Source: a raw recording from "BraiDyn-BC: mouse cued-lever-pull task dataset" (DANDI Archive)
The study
The dataset links cortex-wide calcium imaging to behaviour over 15 sessions in which 25 water-restricted, head-fixed mice learned to pull a lever with the right forelimb within 1 s of a tone, for water.

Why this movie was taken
It is one of many recordings, not chosen for what it shows, and may be uneventful. Awake male VG1-GC#51 (VGluT1-Cre::Ai162, 110 days old), training day 2; 30 of 198 trials rewarded that session. GCaMP6s in excitatory neurons reports population calcium, not single cells, through the intact skull. Olfactory bulbs at top, visual cortex at bottom, left hemisphere on the left. Left panel: blue-excited fluorescence, fixed contrast. Right panel: blue minus violet dF/F against each pixel's 25th percentile, black -4.8% to white +26.3%; some vessel signal remains. 199 frames, 0 to 59.4 s, each averaging 9 raw frames (about 0.3 s), which blurs faster events. No scale. Tones (0.2 s): missed at 3.9, 9.8, 23.9, 29.7, 36.8, 47.9, 53.9 s; successful pull after 15.7 s, water at 16.4 s. Lever pulls fall within 16.4-19.0, 31.1-32.3, 42.2-42.8, 56.9-59.3 s; licks within 1.9-2.6, 16.6-19.8, 30.7-32.3, 41.8-42.5, 56.4-58.9 s. Load-sensor body movement is highest (2 s means) around 2-4, 16-20, 30-34, 42-44, 56-60 s.

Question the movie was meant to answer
How, if at all, does activity across dorsal cortex relate to tones, movement, licking and reward early in training?

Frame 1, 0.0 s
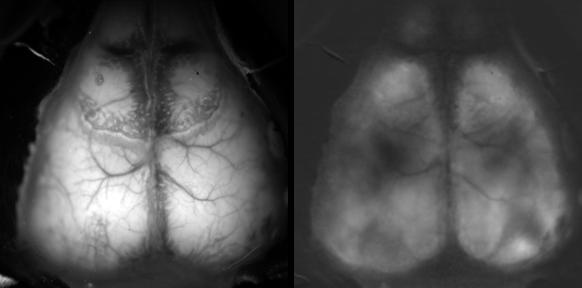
Excitatory neurons across both hemispheres of this mouse's dorsal cortex carry GCaMP6s, so each patch of signal pools calcium from many cell bodies, dendrites and axons, mostly in the upper layers. Secondary and primary motor cortex lie in front, somatosensory cortex behind and lateral to them, retrosplenial cortex along the posterior midline and visual cortex at the back. Thalamic, callosal and other long-range cortical connections link these areas, and neuromodulators shift them together with arousal. In other mice, movement and licking drive broad cortical activity that can swamp sensory responses. The test here is whether tones alone engage cortex on day 2, when the tone probably means little to the mouse, or whether activity follows movement and reward.

Before any tone, lick or pull, cortex is already unevenly active. Frontal motor areas on both sides and the retrosplenial and posterior regions sit above their low-activity baseline, while a patch in each central, probably limb somatosensory, region stays near baseline, darker on the left. The right posterior cortex has a strong focus, probably visual, without an equal partner on the left. The roughly mirrored pattern fits spontaneous activity coordinated between hemispheres, but GCaMP6s decays slowly, so it may include calcium left from earlier behaviour. One frame cannot show whether it is rising or falling, and residual blood signal still outlines vessels.

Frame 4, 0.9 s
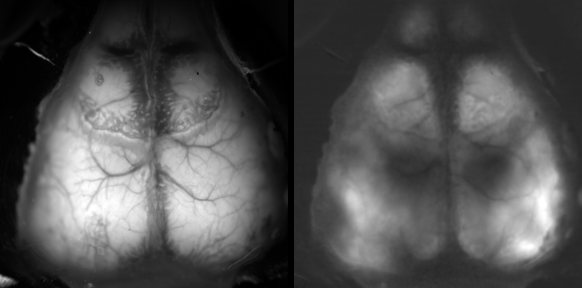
Excitatory activity across dorsal cortex collapses and then rebounds in a new pattern, with no tone, lick or lever pull to trigger it. The signal at the start was falling: over about 0.6 s, motor and limb somatosensory areas on both sides drop below baseline, while retrosplenial and visual cortex end less low. Within the next 0.3 s, frontal motor cortex swings from about -3% to +13% and a lateral to posterior band surges, probably barrel and neighbouring sensory and visual areas. The surge is stronger on the right, but now has a clear left partner. Central limb cortex and retrosplenial cortex stay comparatively low.

A near-synchronous drop and rebound suggests a shared pause in firing followed by a burst, as in the slow fluctuations known from quiet wakefulness. However, body movement over these first 2 s averages the session mean, so the mouse may not be still, and small movements, whisking or rising arousal could also recruit these areas. The rebound is as large in the raw fluorescence and too quick for blood flow, so it is probably calcium, and it shows that activity can surge this strongly without any tone.

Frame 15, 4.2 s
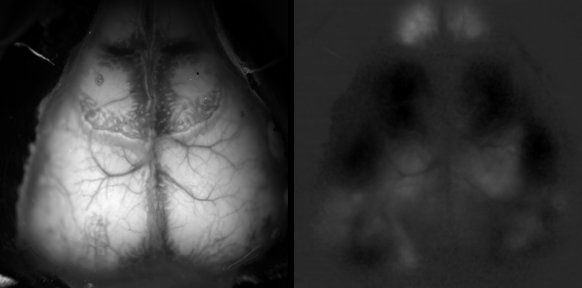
Limb somatosensory cortex switches on in both hemispheres as the mouse starts licking and moving. The broad surge fades by 1.5 s. The central patches that had stayed low begin to rise around 1.8 s, become the most active cortex by 2.1 s, peak near 13% at 2.7-3.0 s and fade to 2-3% by 4.2 s. They keep rising after the licks end at 2.6 s and better match the body movement, so touch and proprioceptive input from limbs and trunk probably drives them, though slow GCaMP6s decay stretches the signal. No lever pull occurs, so this is uninstructed movement.

Meanwhile frontal motor and lateral, probably barrel, cortex fall below baseline by 3.6-4.2 s. Excitatory firing may be dropping there, but movement-related blood volume left uncorrected could add to it. The olfactory bulbs are rising by 1.5 s and stay up, perhaps with sniffing. A small spot at the posterior midline brightens only around the licks (1.8-2.7 s); it overlies the venous sinus, so shifting blood with licking or movement is a likelier source than cortical neurons.

The tone at 3.9 s brings no clear cortical rise by 4.2 s; the limb signal was already fading, and auditory cortex lies at or beyond the lateral edge.

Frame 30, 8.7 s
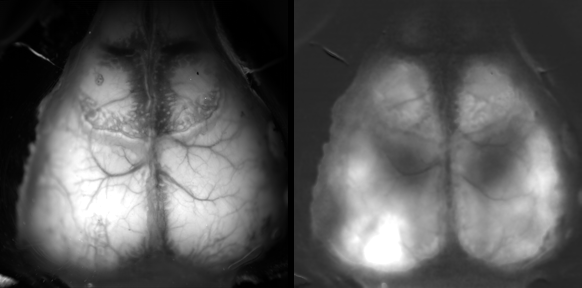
As movement subsides, cortex reverses its pattern: the motor and barrel areas that were suppressed during movement become active, while limb somatosensory cortex falls quiet. By 4.8 s nearly all dorsal cortex is at or below baseline, and the olfactory bulbs fade by 5.7 s. Frontal motor cortex then recovers, and by 6.6 s it forms three mirrored pairs with lateral, probably barrel, and visual cortex. These build gradually to 7.8 s. Over the next 0.9 s, activity spreads between them and into retrosplenial cortex, peaking in left visual cortex, where raw fluorescence also brightens, favouring calcium over a correction artefact.

No lick or pull accompanies this, and the build-up, seconds after the 3.9 s tone, is too slow for a simple sensory response. Spontaneous synchrony through callosal and thalamic connections during quiet wakefulness probably drives it, though unrecorded whisking could contribute. The stronger visual focus was on the right at the start, so the imbalance is not a fixed hemispheric difference.

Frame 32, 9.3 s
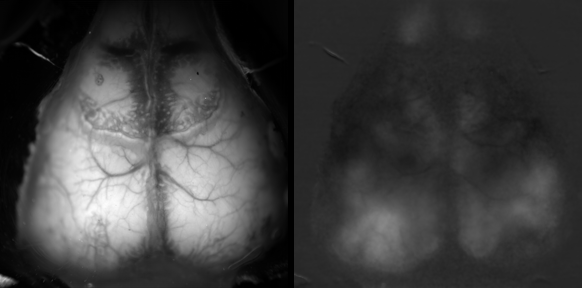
Excitatory activity falls across nearly all dorsal cortex within 0.6 s, ending the slow, broad build-up before the 9.8 s tone. All areas decline together by 9.0 s, but they end at different levels: frontal motor and anterior lateral cortex drop to or below baseline by 9.3 s, while visual and posterior lateral cortex, and more weakly retrosplenial cortex, stay above it. Raw fluorescence dims too, which supports a real calcium drop. Because GCaMP6s decays slowly, firing probably fell sharply and nearly together, through shared thalamic or neuromodulatory drive, although blood volume may deepen the sub-baseline values.

The olfactory bulbs rise only about 1% as cortex falls, more on the left. Near 1.5 s they had already begun to rise during the surge and stayed up through movement, so a link between bulb activity and falling cortex is weak; a brief arousal shift with sniffing is a guess. No lick or pull occurs, and limb cortex does not switch on as it did during the earlier movement. The coming tone will therefore meet a cortex already falling, so its effect must be judged against that decline.

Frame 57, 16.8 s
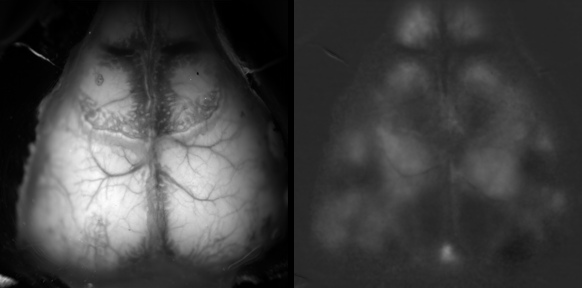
Dorsal cortex swings repeatedly between shared high and low states, then switches to a movement pattern as the mouse pulls and licks. Activity keeps falling through the 9.8 s tone, then frontal motor, barrel and posterior lateral cortex surge together at 10.5 s, 0.7 s after it. More surges follow, a frontal-led one at 12.3 s, then broad ones at 13.2, 14.7 and 15.6 s, separated by abrupt drops in which frontal and anterior lateral cortex falls well below baseline (14.1-14.4 s). Visual cortex does not simply follow: its posterior part stays below baseline at 12.0-12.6 s while frontal cortex is high, and joins fully at 13.2 s. The 12.3-14.7 s surges have no tone, lick or pull near them, so spontaneous synchrony remains a sufficient explanation for the one after the 9.8 s tone. The 15.6 s surge straddles tone onset and comes 0.8 s before the pull, so tone, movement preparation and coincidence cannot be separated.

At 16.8 s, 0.4 s after pull onset and water, that pattern has given way to mirrored limb somatosensory patches, small anterior frontal foci and active olfactory bulbs. The limb patches resemble those near 2 s, when there was neither pull nor reward, so body movement probably drives them. Both hemispheres engage despite a right-forelimb pull, suggesting whole-body movement. The frontal foci may reflect lick-related motor cortex, but pull, licking and reward overlap. The posterior midline spot returns with pulling and licking, fitting movement-linked blood in the sinus.

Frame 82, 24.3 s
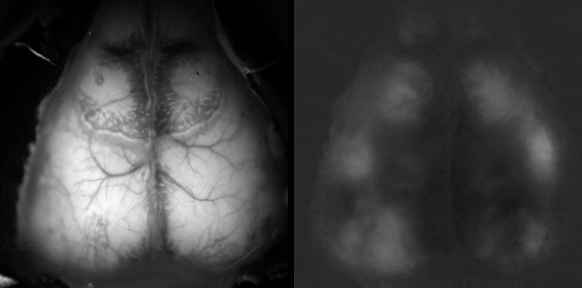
Limb somatosensory cortex stays engaged through the pull and licking bout, then quiet-state activity returns. Both limb patches strengthen from 7% at 16.8 s to about 14% near 19 s while barrel and visual cortex sit below baseline, repeating the earlier movement pattern. Sustained touch and proprioceptive input probably drives the patches, helped by slow GCaMP6s decay; the posterior drop may combine reduced firing with uncorrected blood volume. The anterior frontal foci fade by 18.6 s, just as licking resumes, which weakens the lick-motor reading. The posterior midline spot persists to 19.5 s and fades as the bout ends, still consistent with movement-linked sinus blood.

By 20.4 s, after the last lick, activity spreads through anterolateral motor and sensory cortex. Visual cortex then switches on, left before right, from 21.0 s, and by 21.9 s frontal motor cortex is suppressed and limb cortex fading. Most cortex is low at 23.1 s.

Mirrored frontal, barrel and visual patches have formed by 23.7 s as the olfactory bulbs fade, before the missed tone at 23.9 s. Frontal and barrel cortex do not change across the tone. Left visual cortex alone doubles, from 6% to 13%, at 24.0 s and is back to 7% at 24.3 s. A brief tone or arousal response is possible there, but being one-sided and unrepeated at the two earlier missed tones, it may equally be spontaneous.

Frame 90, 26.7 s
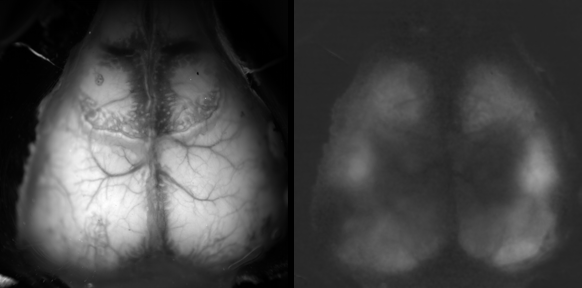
Left and right posterior cortex briefly part ways, then return to a shared pattern. By 24.6 s the mirrored patches have weakened, most clearly in left visual cortex, so they do not build into a sustained response to the 23.9 s tone. Over the next 0.6-0.9 s, right visual and neighbouring posterior lateral cortex surges to about 14%, while left posterior cortex sinks below baseline around a shrinking visual remnant. Right barrel cortex strengthens from about 4% to 12% while its left partner stays at 0-5%, yet frontal motor cortex remains moderately active on both sides. By 26.7 s left barrel and visual cortex have recovered, and medial posterior cortex, probably including retrosplenial areas, rises weakly on both sides.

Callosal and shared thalamic drive therefore do not keep the hemispheres locked together. Separate local or thalamic drive to each side could explain this, as could unmeasured left-sided whisking or visual input. No lick or pull occurs, and limb cortex stays quiet, unlike during earlier movement.

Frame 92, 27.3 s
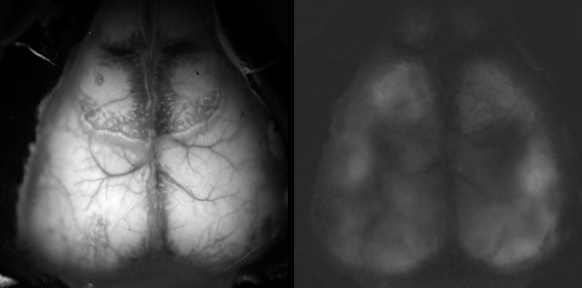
Excitatory activity surges across both hemispheres at once, then collapses within about 0.3 s, with no tone, lick or pull to trigger it. At 27.0 s frontal motor, barrel and visual cortex brighten together, and the rise extends into medial and retrosplenial cortex; limb cortex lags, most on the right. By 27.3 s most of this is gone, leaving a left frontal focus, a right barrel focus that is weaker than before, and faint medial posterior activity.

The near-simultaneous onset suggests shared thalamic or neuromodulatory drive, quickly re-synchronising hemispheres that had diverged a second or two earlier. The fall is fast for GCaMP6s, but raw fluorescence rises and falls just as much while a bright structure outside the brain stays constant, so a light fluctuation does not explain it. Firing probably stopped abruptly, and a following rise in blood volume, if incompletely corrected, could steepen the decline.

The olfactory bulbs change by only about 1%, rising with the surge and into its fall, so this event adds no evidence for sniffing or an arousal shift.

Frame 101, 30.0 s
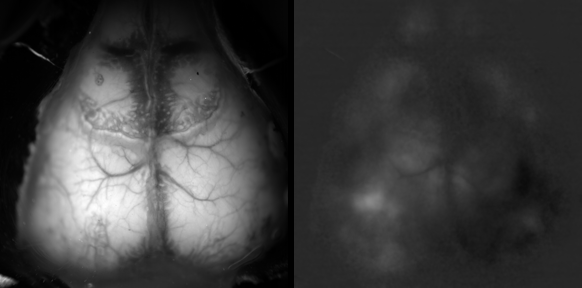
Excitatory activity shifts from the lateral sensorimotor pattern to a midline network, then to the left hemisphere. At 27.6 s frontal motor and much of lateral cortex drops below baseline, leaving weak limb and medial posterior patches. By 28.2-28.8 s retrosplenial and medial frontal cortex are active on both sides, with a rim around a quieter core in each posterior cortex, probably higher visual areas around primary visual cortex. These areas are densely interconnected and co-fluctuate at rest in other mice, so internally generated activity is likely, with no lick or pull.

A left posterior lateral focus, probably posterior barrel or parietal cortex, builds from 28.2 s to about 16% at 29.1-29.4 s with no equal right partner. Left limb cortex rises with it, to 10% at 29.4 s against 4% on the right, before any pull. This again suggests local or one-sided drive; small movements or touch on the right side of the body could supply it, but neither was resolved.

By 30.0 s, 0.3 s after the missed tone, most cortex has fallen, right posterior lateral cortex below baseline, while the left focus persists and the olfactory bulbs barely change. The right side was already fading at 29.4 s and movement increases around 30 s, so tone, arousal and spontaneous decline cannot be separated.

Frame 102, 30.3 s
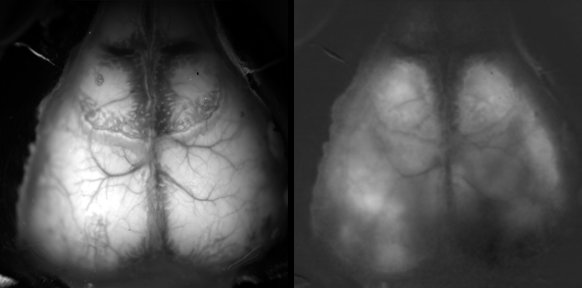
Frontal motor cortex switches on in both hemispheres within about 0.3 s, just before the mouse licks at 30.7 s and pulls at 31.1 s. Barrel and neighbouring lateral cortex rise with it, as a strip on the right and a broader zone on the left that merges with the persisting posterior focus. Left visual cortex brightens too, while right medial posterior cortex stays near or below baseline, so the posterior asymmetry survives. Limb cortex gains less and keeps its left bias, and the olfactory bulbs stay low and unchanged.

Movement preparation, rising arousal or the first body movements could drive this. It also comes 0.6 s after the tone, but the 3.9 s tone brought no early rise, and similar surges have occurred without tones. Spontaneous synchrony therefore remains possible.

Raw fluorescence rises as much while a bright structure outside the brain stays constant, and right posterior cortex remains quiet, so brain motion or a light fluctuation does not explain the rise.

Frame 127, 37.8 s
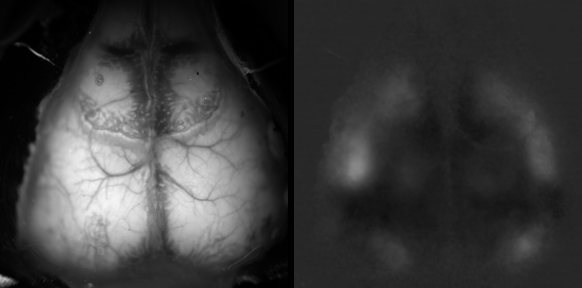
Limb somatosensory cortex becomes strongly active in both hemispheres during an unrewarded pull, so this pattern does not depend on water. By 31.5 s the central frontal motor surge has given way to limb patches, with activity left around the frontal rim; the right patch has caught up with the left. The patches persist at 32.7 s, after pulling and licking end, have halved by 34.2 s and are gone by 35.1 s, as frontal motor and left barrel cortex sink below baseline. Limb feedback from continuing body movement probably sustains them, with slow GCaMP6s decay. Unlike during the rewarded bout, left visual and posterior lateral cortex stay active and the right recovers, so posterior suppression is not obligatory with movement. The posterior midline spot again appears only during the licks and pulls.

The olfactory bulbs rise while much of cortex is active, and peak near 34.8 s, over 2 s after the last lick, before fading by 35.7 s. They therefore follow movement or arousal with a delay rather than opposing cortex.

By 36.6 s, before the missed tone, the quiet frontal-barrel-visual pattern has returned, with right posterior cortex low. One second after the tone, barrel activity persists, right visual cortex partly recovers and the left fades, giving no clear tone response, though a brief one could be missed.

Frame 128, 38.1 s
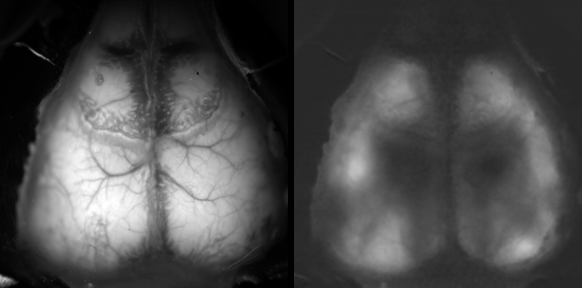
Excitatory activity surges through frontal motor, barrel and visual cortex of both hemispheres within about 0.3 s, with no lick or pull. Frontal motor cortex gains strongly on both sides. Left visual cortex, faint a moment earlier, becomes a broad active zone that spreads toward barrel cortex through territory that had been near or below baseline. Right visual cortex intensifies as a more compact focus, and retrosplenial cortex rises only modestly.

Limb somatosensory cortex barely joins, by about 1% on each side: the right patch now stands out as a quiet core, so this is not the movement pattern. The surge resembles those at 8.7 and 27.0 s, favouring shared thalamic or neuromodulatory drive acting on coupled hemispheres, perhaps with unrecorded whisking. It begins too late after the 36.8 s tone for a simple sensory response, though a delayed arousal effect is possible. Raw fluorescence rises as much while a bright structure outside the brain stays constant, so a light or motion fluctuation does not explain it.

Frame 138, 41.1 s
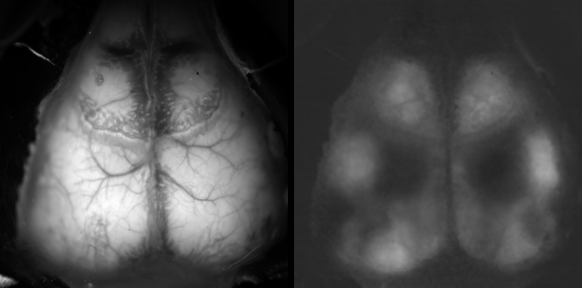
Excitatory activity collapses across dorsal cortex, then restarts in left visual cortex before motor and barrel cortex rejoin. The surge has largely faded by 38.7 s, and by 39.0 s most areas sit at or below baseline, with the deepest dips in posterior lateral cortex. At 39.6 s left visual and neighbouring medial posterior cortex is strongly active, while its right partner rises only weakly and right barrel cortex is below baseline. Raw fluorescence brightens there too, so motion or correction error is unlikely to explain it.

By 40.2 s mirrored frontal and barrel pairs return. They strengthen to 41.1 s, most in right barrel cortex, as the left visual zone shrinks to a posterior focus. One-sided visual or thalamic drive could start this sequence, with shared drive or whisking then recruiting both hemispheres, but neither was measured.

Limb cortex stays quiet, and no tone, lick or pull occurs. The frontal-barrel build-up begins over 1.5 s before the lick at 41.8 s, so movement preparation is possible, but similar build-ups led to no movement.

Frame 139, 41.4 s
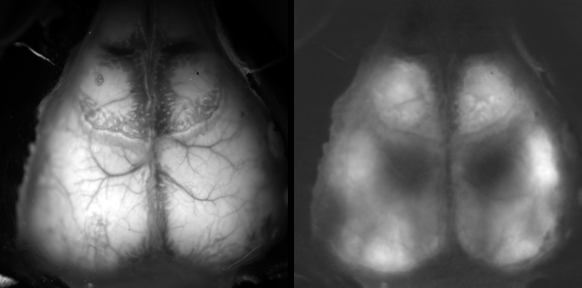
Frontal motor, barrel and visual cortex surge together in both hemispheres about 0.4 s before the mouse licks at 41.8 s and 0.8 s before it pulls. The build-up that began near 40.2 s steepens sharply: right barrel cortex reaches the highest level, about 23%, and spreads backward, and right visual cortex catches up with the left, largely erasing the posterior asymmetry. Retrosplenial cortex rises modestly. The limb cores stay quiet and narrow as activity encroaches on their edges, so limb feedback has not yet engaged.

The surge at 30.3 s led licking by a similar interval, but followed a tone; here the last tone was 4.6 s earlier, so no tone is needed for this kind of pre-movement rise. Movement preparation, rising arousal or early whisking could drive it. However, similar surges at 27.0 and 38.1 s led to no lick or pull, so coincidence remains possible. Raw fluorescence rises as much while a bright structure outside the brain stays constant, so motion or light does not explain it.

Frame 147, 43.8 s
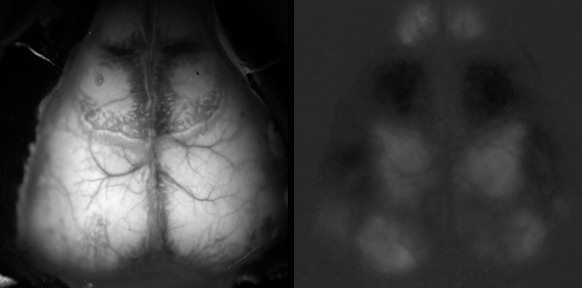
Limb somatosensory cortex takes over from the frontal-barrel-visual surge as the mouse licks and pulls, though no tone precedes this pull for over 5 s. The surge holds to 41.7 s, then has lost more than half its height in frontal and barrel cortex by 42.3 s, just after pull onset, while the quiet limb cores fill in. Both limb patches are strongest around 42.9 s and still visible at 43.8 s, a second after the pull ends, with an anterolateral extension that is probably forelimb cortex. Continuing body movement probably drives them through touch and proprioception, and their bilateral spread again argues against a purely right-forelimb signal.

Frontal motor and left barrel cortex sink below baseline by 43.5 s as the olfactory bulbs rise, probably through reduced firing plus uncorrected blood volume. Left visual cortex stays active throughout; the right fades, then partly returns. The surge-to-limb sequence seen around 30-32 s thus recurs without a tone or water, tying it to movement or arousal.

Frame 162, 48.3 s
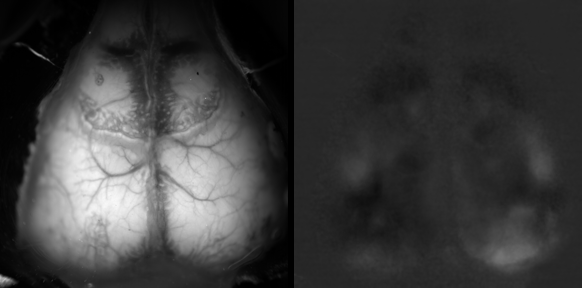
Excitatory activity rises across nearly all dorsal cortex, then sinks into a prolonged low state before restarting unevenly. At 44.4-44.7 s, after the pull has ended, frontal motor, barrel and visual cortex surge together with the limb patches, which gain about 5%, whereas most earlier surges reached limb cortex only weakly. Movement-related arousal plus shared thalamic drive could explain this; raw fluorescence rises as much while a bright structure outside the brain stays constant, so motion or light does not.

By 45.3 s most areas have collapsed, and at 45.6-46.8 s barrel and medial frontal motor cortex lie far below baseline on both sides. Limb cortex joins the low on the left, while the right patch stays near baseline, and the olfactory bulbs fade. Reduced firing and delayed, uncorrected blood volume probably combine, but visual cortex surged most without the deepest dip, so blood following local activity is not enough.

Recovery is under way by 47.4 s, before the missed tone at 47.9 s. Right visual cortex then jumps from 0 to 7% at 48.0 s, reversing the earlier left bias, and barrel foci return by 48.3 s. The visual jump begins within about 0.4 s of the tone, so a brief response is possible, but it is one-sided and earlier one-sided visual rises had no tone.

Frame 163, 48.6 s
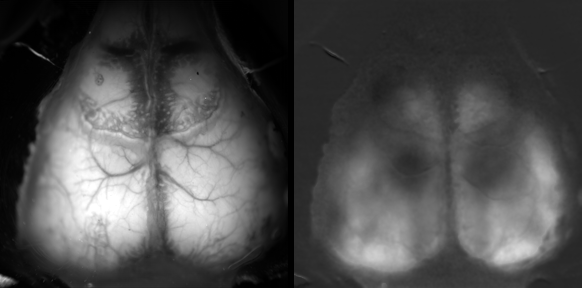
Excitatory activity surges across both hemispheres within about 0.3 s, ending the uneven recovery from the low state. Left visual and posterior lateral cortex, at or below baseline a moment earlier, jumps to nearly match the right, so the posterior imbalance largely disappears. Barrel cortex strengthens into long lateral bands and retrosplenial cortex joins strongly, by about 10%. In front, only the medial motor areas rise, as a mirrored pair, while lateral frontal cortex stays near baseline, so this surge is led from the back rather than the front. The limb cores stay quiet, and no lick or pull occurs, so this is not the movement pattern.

Shared thalamic or neuromodulatory drive probably re-synchronises the hemispheres, as at 27.0 s. The surge comes 0.7 s after the missed tone, much like those at 10.5 and 30.3 s, so a delayed arousal response is possible; similar surges without tones mean coincidence is too. Raw fluorescence brightens as much over posterior cortex on both sides while a bright structure outside the brain stays constant, supporting real calcium rather than light or motion.

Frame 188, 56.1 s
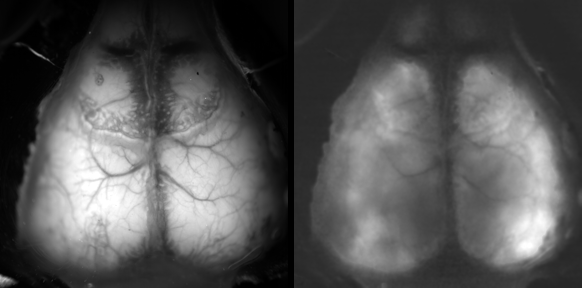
Excitatory activity rebuilds from a low state into a broad surge across frontal motor, barrel and posterior cortex just before the mouse licks at 56.4 s and pulls at 56.9 s. The previous surge has collapsed by 49.8 s, leaving posterior lateral cortex far below baseline on both sides, probably through reduced firing plus uncorrected blood volume. Medial frontal and retrosplenial cortex recover first, faintly, then mirrored barrel foci grow, stronger on the right.

The barrel foci are present at 53.7 s, before the missed tone. Right barrel and frontal cortex gain by 54.9 s as retrosplenial cortex fades, so a tone contribution cannot be isolated. The surge proper begins at 55.5 s, over 1.5 s after the tone.

By 56.1 s right posterior lateral and visual cortex has climbed to about 20%, the olfactory bulbs rise, and both limb cores have filled in to about 10%. Limb cortex is therefore engaged before the lick sensor or lever registers anything, so body movement or posture change probably starts first, or limb cortex shares the preparatory drive. Similar surges preceded licks at 30.3 and 41.4 s at differing delays from tones, favouring movement preparation, arousal or early body movement over a tone response. Raw fluorescence rises as much while a bright structure outside the brain stays constant, so light or motion does not explain the rise.

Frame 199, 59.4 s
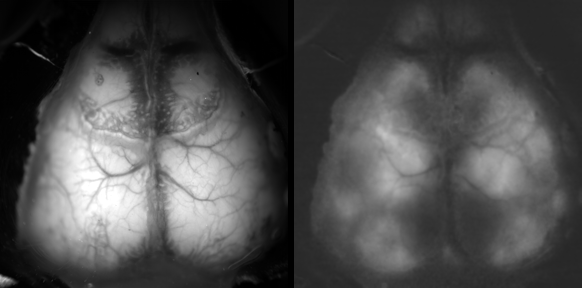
Limb somatosensory cortex reaches its strongest level in both hemispheres as the mouse licks and pulls, and it outlasts the surge that came before. At 56.7 s, around pull onset, the surge peaks in right barrel and visual cortex while limb cortex climbs to about 20%. Barrel and frontal signals then decline, and by 58.2 s frontal motor cortex has fallen to 5% as the olfactory bulbs near their peak. Frontal motor cortex partly recovers, to about 10%, at 58.8-59.1 s as licking and pulling resume, so it is not simply suppressed during movement. The limb patches stay distinct to 59.4 s, so continuing touch and proprioceptive input probably drives them, stretched by GCaMP6s decay.

Retrosplenial cortex ends near baseline and medial frontal cortex low, so neither shares the sustained movement activity, whereas visual cortex stays moderately active on both sides. The posterior midline spot appears with licking and pulling, fades during the pause at 57.9-58.2 s, returns at 58.5 s and fades by 59.4 s. It brightened in all five bouts, including the one without a pull, fitting movement-linked sinus blood.

This is the third surge-to-limb sequence without water, which ties the pattern to movement or arousal. Across this minute, tones bring no consistent response; movement and spontaneous synchrony dominate, and one rewarded trial cannot isolate reward.

